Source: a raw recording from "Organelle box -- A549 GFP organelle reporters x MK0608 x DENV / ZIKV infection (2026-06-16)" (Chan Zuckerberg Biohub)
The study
Live A549 human lung adenocarcinoma cells carry one GFP organelle marker and one mCherry virus reporter per well. Wells are uninfected or infected with dengue or Zika virus, with MK-0608, an inhibitor of viral genome replication, or its solvent DMSO.

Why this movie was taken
It is one of several fields from well D3 (dengue virus plus 30 µM MK-0608), to be compared with infected DMSO and uninfected wells. Top left: GFP-tagged G3BP1, a stress granule marker, as a maximum projection that may not span the whole cell depth. Top right: label-free phase, one plane. Bottom left: mCherry pAL40, the dengue infection sensor; from general knowledge, not the record, such sensors are anchored in the endoplasmic reticulum and move into the nucleus once cut by the viral protease. Bottom right: merge, GFP green, mCherry magenta. Spinning-disk confocal; 0.353 µm per pixel. Only four frames, at 0, 6, 12 and 18 h after the first; filming began a few hours after virus addition, dose not given. Events between frames are unseen. Contrast is fixed, gamma 0.7; bright parts can saturate. No bleaching, drift or focus correction.

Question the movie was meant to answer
In dengue-exposed cells given MK-0608, do the sensor's location and the G3BP1 distribution change over 18 h, and in which cells?

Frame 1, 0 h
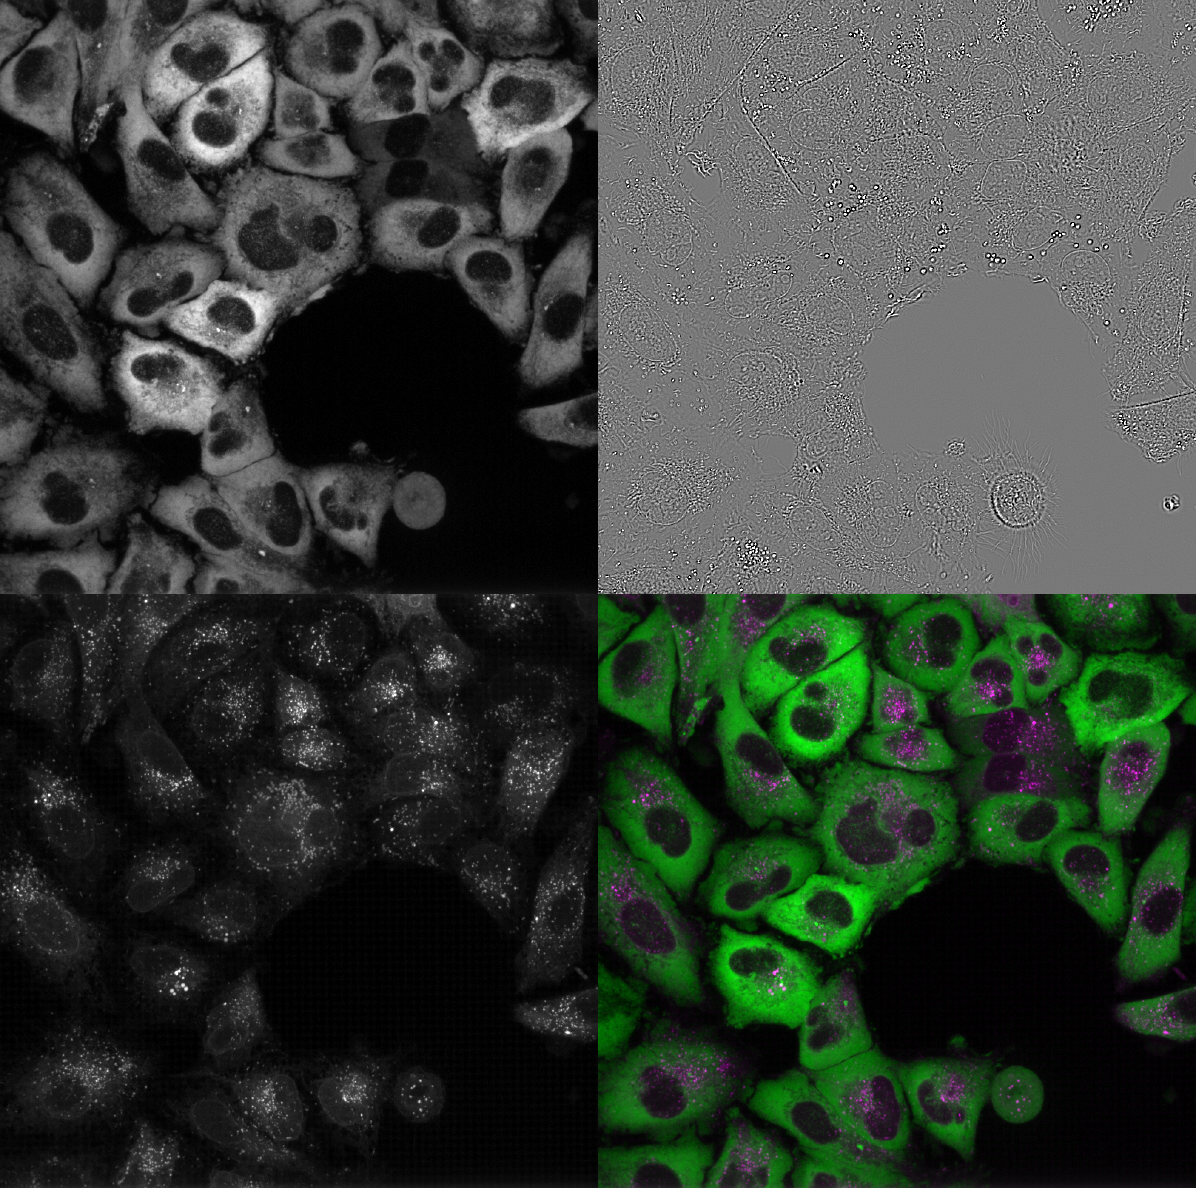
These A549 epithelial cells are at an early baseline: G3BP1 is dispersed, and the dengue sensor shows no clear sign of cleavage. G3BP1 is an RNA-binding protein that normally diffuses through the cytoplasm. When stress stalls translation, it condenses with untranslated mRNA into granules. Here it fills the cytoplasm smoothly and spares the nuclei, at levels that differ between cells, including one very dim pair. The few bright specks, usually one or two beside a nucleus, overlap sensor puncta little more than chance would give. Uninfected cells of this line carry similar specks, so they are probably not a stress response to virus.

The sensor outlines some nuclear envelopes faintly, as expected of an ER-anchored protein, but much of it sits in perinuclear puncta, probably lysosomes or aggregates. No nucleus is strikingly filled. Dengue's protease must be made from viral RNA, and MK-0608, a nucleoside analogue, should block the polymerase that amplifies it, leaving only incoming genomes to translate. The test is whether the sensor stays out of nuclei, and whether G3BP1 stays dispersed.

The monolayer looks healthy around a cell-free gap. Many nuclei are lobed or multiple, as they are in uninfected wells, so this is a trait of the line. One rounded cell at the gap, with radiating retraction fibres and no G3BP1-free nucleus, is probably in mitosis.

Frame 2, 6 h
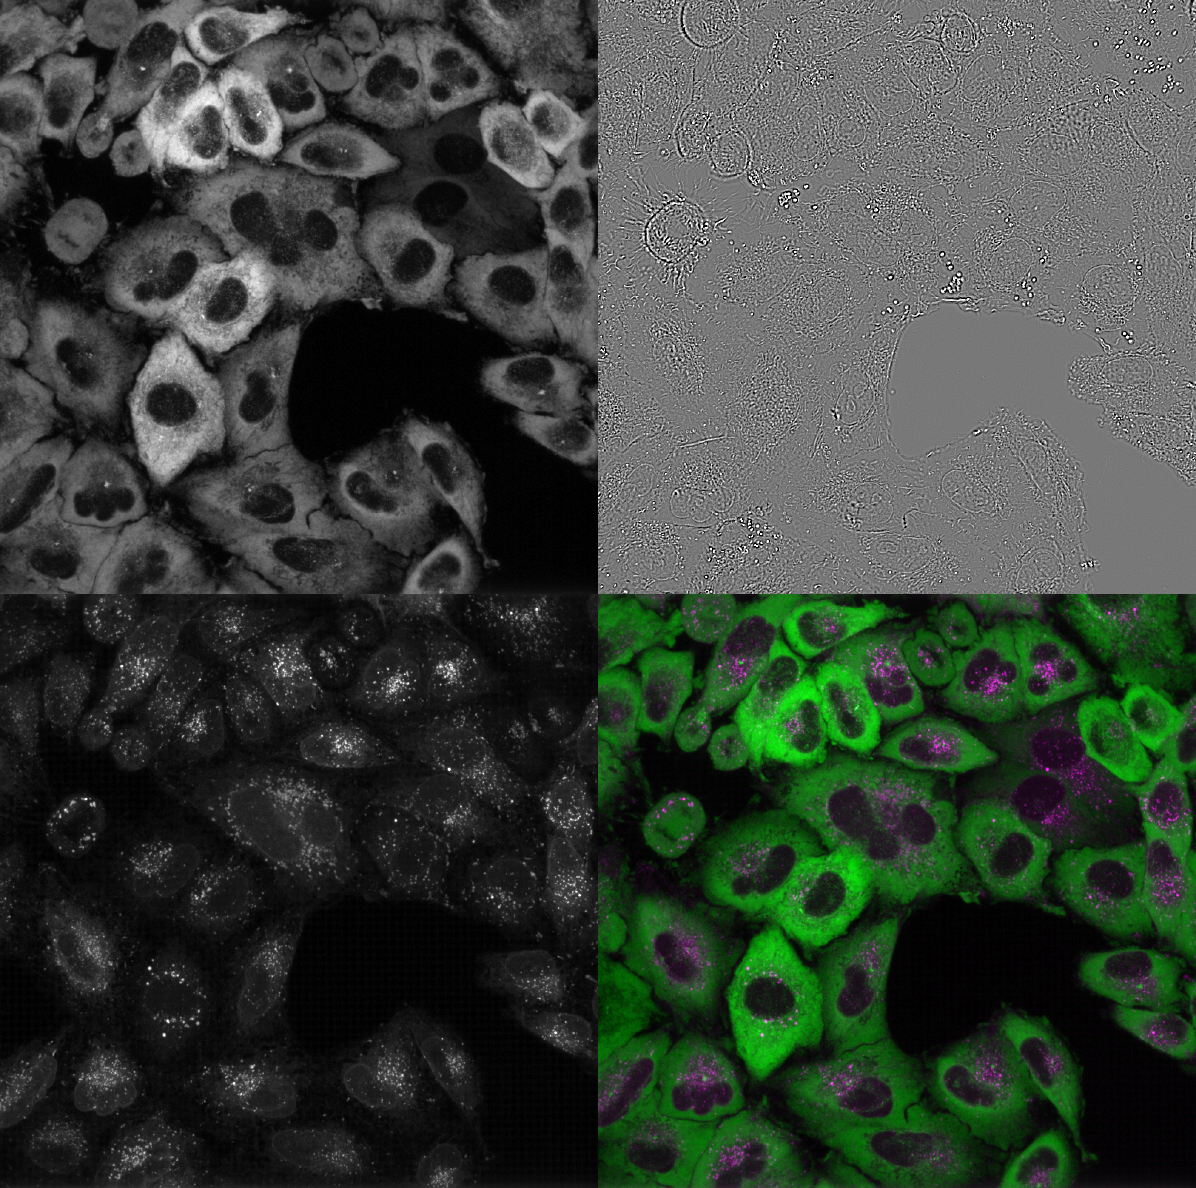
The monolayer is still growing and moving, with neither clear sensor cleavage nor stress granule assembly. The sensor remains in perinuclear puncta and faint nuclear envelopes, and no nucleus has convincingly filled. The dim-G3BP1 pair has nuclei that look sensor-tinted in the merge, but they did at 0 h too, where little G3BP1 masks the sensor. This is not simply too early for dengue protease: in an infected field given only DMSO, about a quarter of nuclei already hold at least twice the sensor of their cytoplasm, against about 5% here. The lag fits MK-0608 slowing viral amplification, though one field per treatment cannot exclude differences in infection. G3BP1 stays diffuse with only sparse specks, so there is no sign of widespread translational arrest.

Cells are dividing. The rounded cell at the gap is gone and spread cells occupy its place, probably including its daughters. A newly rounded cell left of the large multilobed cell has retraction fibres, peripheral sensor puncta and a dark band in its G3BP1 that is probably a chromosome plate. Other cells toward the top have rounded too, and two close pairs of small round cells there are probably new daughters. A strongly expressing cell near the dim pair is apparently replaced by two. Cells bordering the gap have spread inward, narrowing it. In the bright cell left of the gap, clustered puncta now ring the nucleus, suggesting vesicle redistribution rather than cleavage.

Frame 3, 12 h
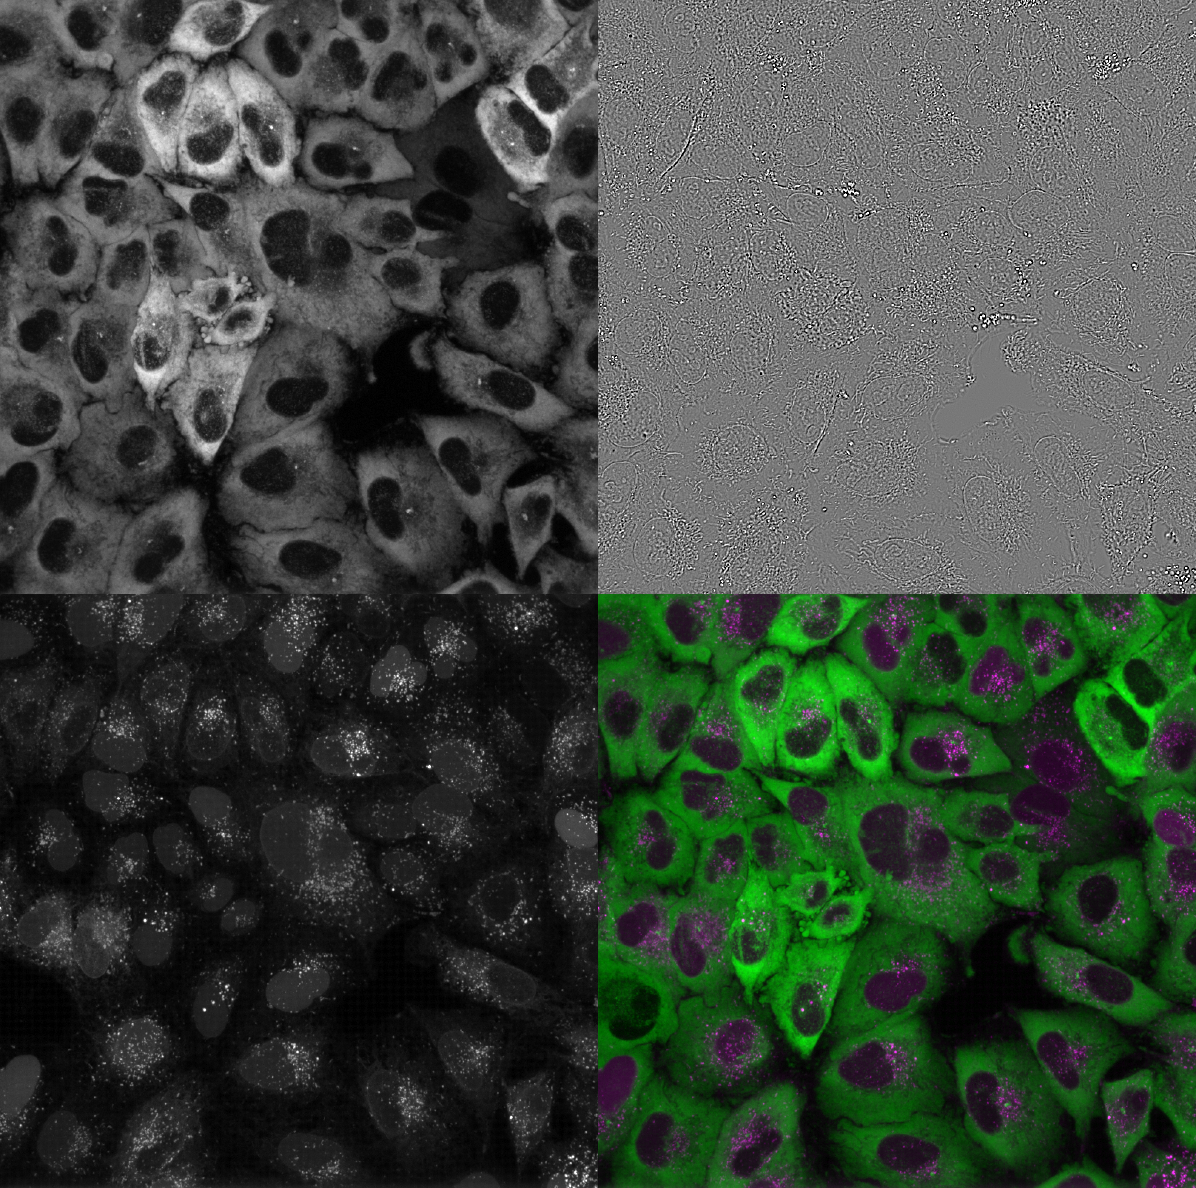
The dengue sensor has now accumulated in many nuclei, the first clear sign here of protease cleavage despite MK-0608. In about a fifth of measured nuclei it is at least twice as strong as in the surrounding cytoplasm, clearest in cells left of and beside the gap and at the field edges. The large multilobed cell has filled more weakly, its nucleus now evenly lit rather than rimmed, and the dim-G3BP1 pair has barely changed. A cell right of the large multilobed cell, beside the gap, keeps a dark, rimmed nucleus, so the response is uneven. Drug-independent or spontaneous cleavage is unlikely, because uninfected cells with or without MK-0608 keep the sensor out of their nuclei over the same time. An infected DMSO field has about three quarters of its nuclei filled by now and looked like this one about 6 h earlier, so the drug probably delays the response rather than preventing it. Incomplete polymerase inhibition is one explanation; protease translated from incoming genomes may contribute. Perinuclear puncta persist, as they do in uninfected cells.

G3BP1 remains diffuse, with isolated specks, even where nuclei are filled. Cleavage is therefore not accompanied by visible stress granules here; flaviviruses including dengue are known to suppress them [PMC6613768].

The monolayer keeps growing and has nearly closed the gap. Two small, strongly expressing cells with blebs on their outer edges are probably new daughters finishing division, and the previously rounded cell has given way to spread ones.

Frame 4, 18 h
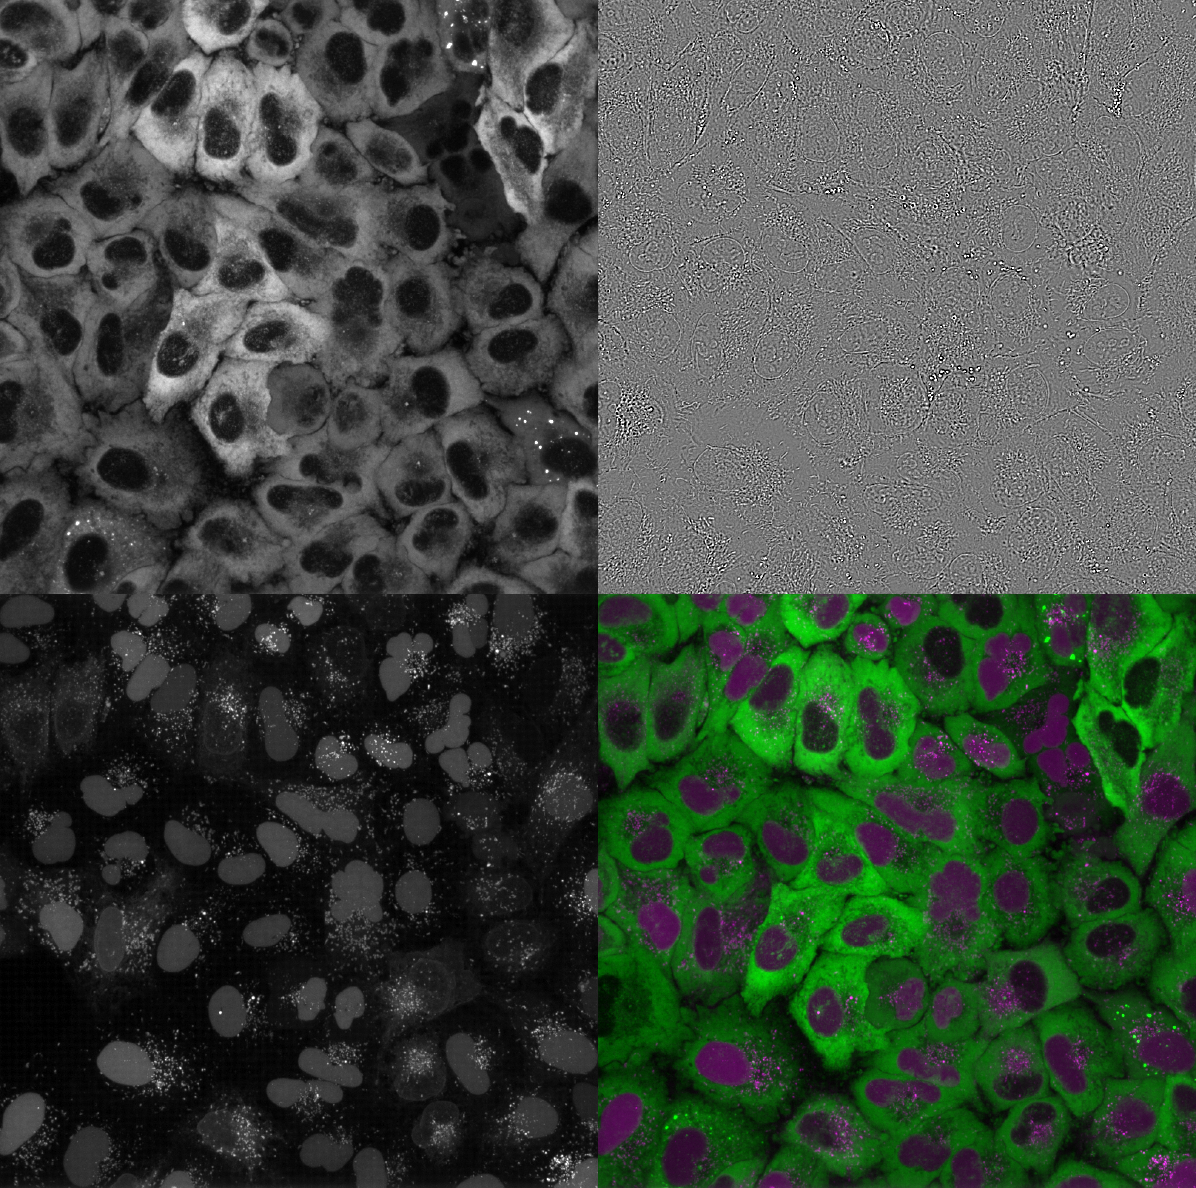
The dengue sensor response has spread to most cells. In about two thirds of measured nuclei, lobed and ordinary alike, the sensor is now at least twice as strong as in the cytoplasm. Typical nuclear signal has roughly doubled since 12 h while the diffuse cytoplasmic signal has fallen by about 40%, as expected when protease frees an ER-anchored pool. Uninfected cells given the same drug show no such shift, so this is dengue-dependent cleavage that MK-0608 has slowed but not stopped. Related nucleosides inhibit flaviviruses with half-maximal doses of 5–15 µM [PMC4862633], so partial escape at 30 µM is plausible. Two neighbours near the former gap's right side have only weakly filled nuclei and a few others stay rimmed, perhaps because they are uninfected or were infected later. Some dark cells, at the left edge and upper right, carry little or no sensor and cannot report infection.

G3BP1 has now condensed into bright cytoplasmic foci in about three cells, at the right, top and lower-left edges. All three appear to have filled nuclei, and their foci mostly lack sensor signal, so these are probably true stress granules. Most filled cells still keep G3BP1 diffuse. Granules like these are absent from uninfected fields with MK-0608 and commoner in infected DMSO cells, which points to infection, probably through viral RNA sensing, rather than drug stress.

The gap has closed, and spread, strongly expressing cells occupy the blebbing pair's area, supporting completed division.

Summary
A549 cells carry an ER-anchored sensor that should release mCherry into nuclei when dengue protease cuts it, and G3BP1, which condenses into granules when translation stalls. At 0 and 6 h, the sensor sat in perinuclear puncta and faint nuclear envelopes, and G3BP1 was diffuse. Nuclei with at least twice the sensor of their cytoplasm rose from none at 0 h and about 5% at 6 h to about 22% at 12 h and 67% at 18 h, while the diffuse cytoplasmic signal dimmed, consistent with a pool moving from ER to nucleus. Uninfected fields, with or without MK-0608, stayed at 2% or less throughout, so the shift depends on virus. An infected DMSO field ran about 6 h ahead, with about 26% at 6 h and 77% at 12 h, and its nuclei ended brighter. MK-0608 therefore seems to delay dengue protease, not prevent it, through incomplete inhibition, protease made from incoming genomes, or both. G3BP1 stayed diffuse in nearly all cells through 12 h; at 18 h about three cells held bright cytoplasmic foci, probably stress granules. Meanwhile cells rounded, probably divided, spread and closed the gap between 12 and 18 h, so the population remained proliferative, with no widespread death visible.

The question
Largely answered. The sensor's location clearly changes: nuclei are unfilled at 0 and 6 h, many fill by 12 h, and most are filled at 18 h, including a multilobed nucleus near the large cell's former place and the cluster in the dim-G3BP1 pair's area. Two neighbours right of the former gap fill only weakly, several others stay rimmed, and a few cells carry too little sensor to report. G3BP1 changes in only about three cells, at the right, top and lower-left edges at 18 h, all apparently with filled nuclei. Comparable granules are missing from uninfected fields and present in roughly ten cells of the infected DMSO field at 18 h, so they too appear tied to infection. The delay of about 6 h rests on two drug-treated fields and one DMSO field, each treatment in a single well; the dose and the time of drug addition are not given, and six-hour gaps hide onset times and transient granules.

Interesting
1. Weakly responding cells often adjoin each other. The two right of the former gap at 18 h lie near the single rimmed cell of 12 h and may be its daughters, suggesting a late-infected or protected lineage. Low confidence, as the division was unseen. Frequent imaging with lineage tracking, then dengue RNA or NS3 staining, would test it.

2. Sensor puncta persist beside filled nuclei while the diffuse cytoplasmic signal fades. Uninfected cells have them too, so infection does not make them. They may be lysosomal mCherry, whose fluorescence is known to persist in lysosomes [PMC3931630], and so be inaccessible to protease. The persistence is clear, the identity moderately likely. LAMP1 or LysoTracker co-imaging and a cleavage-resistant sensor would test it.

3. The dim-G3BP1 area holds two main nuclei at 12 h but a cluster of small, lobed, sensor-filled nuclei at 18 h. Lobed and multiple nuclei are common in uninfected wells, and in one uninfected DMSO field the place of a dim cell with two nuclei held a group of four 6 h later. Abnormal division of an already multinucleate cell is therefore more likely than a viral or drug effect; cell replacement remains possible. Low to moderate confidence. DNA and lamin imaging every few minutes would settle it.

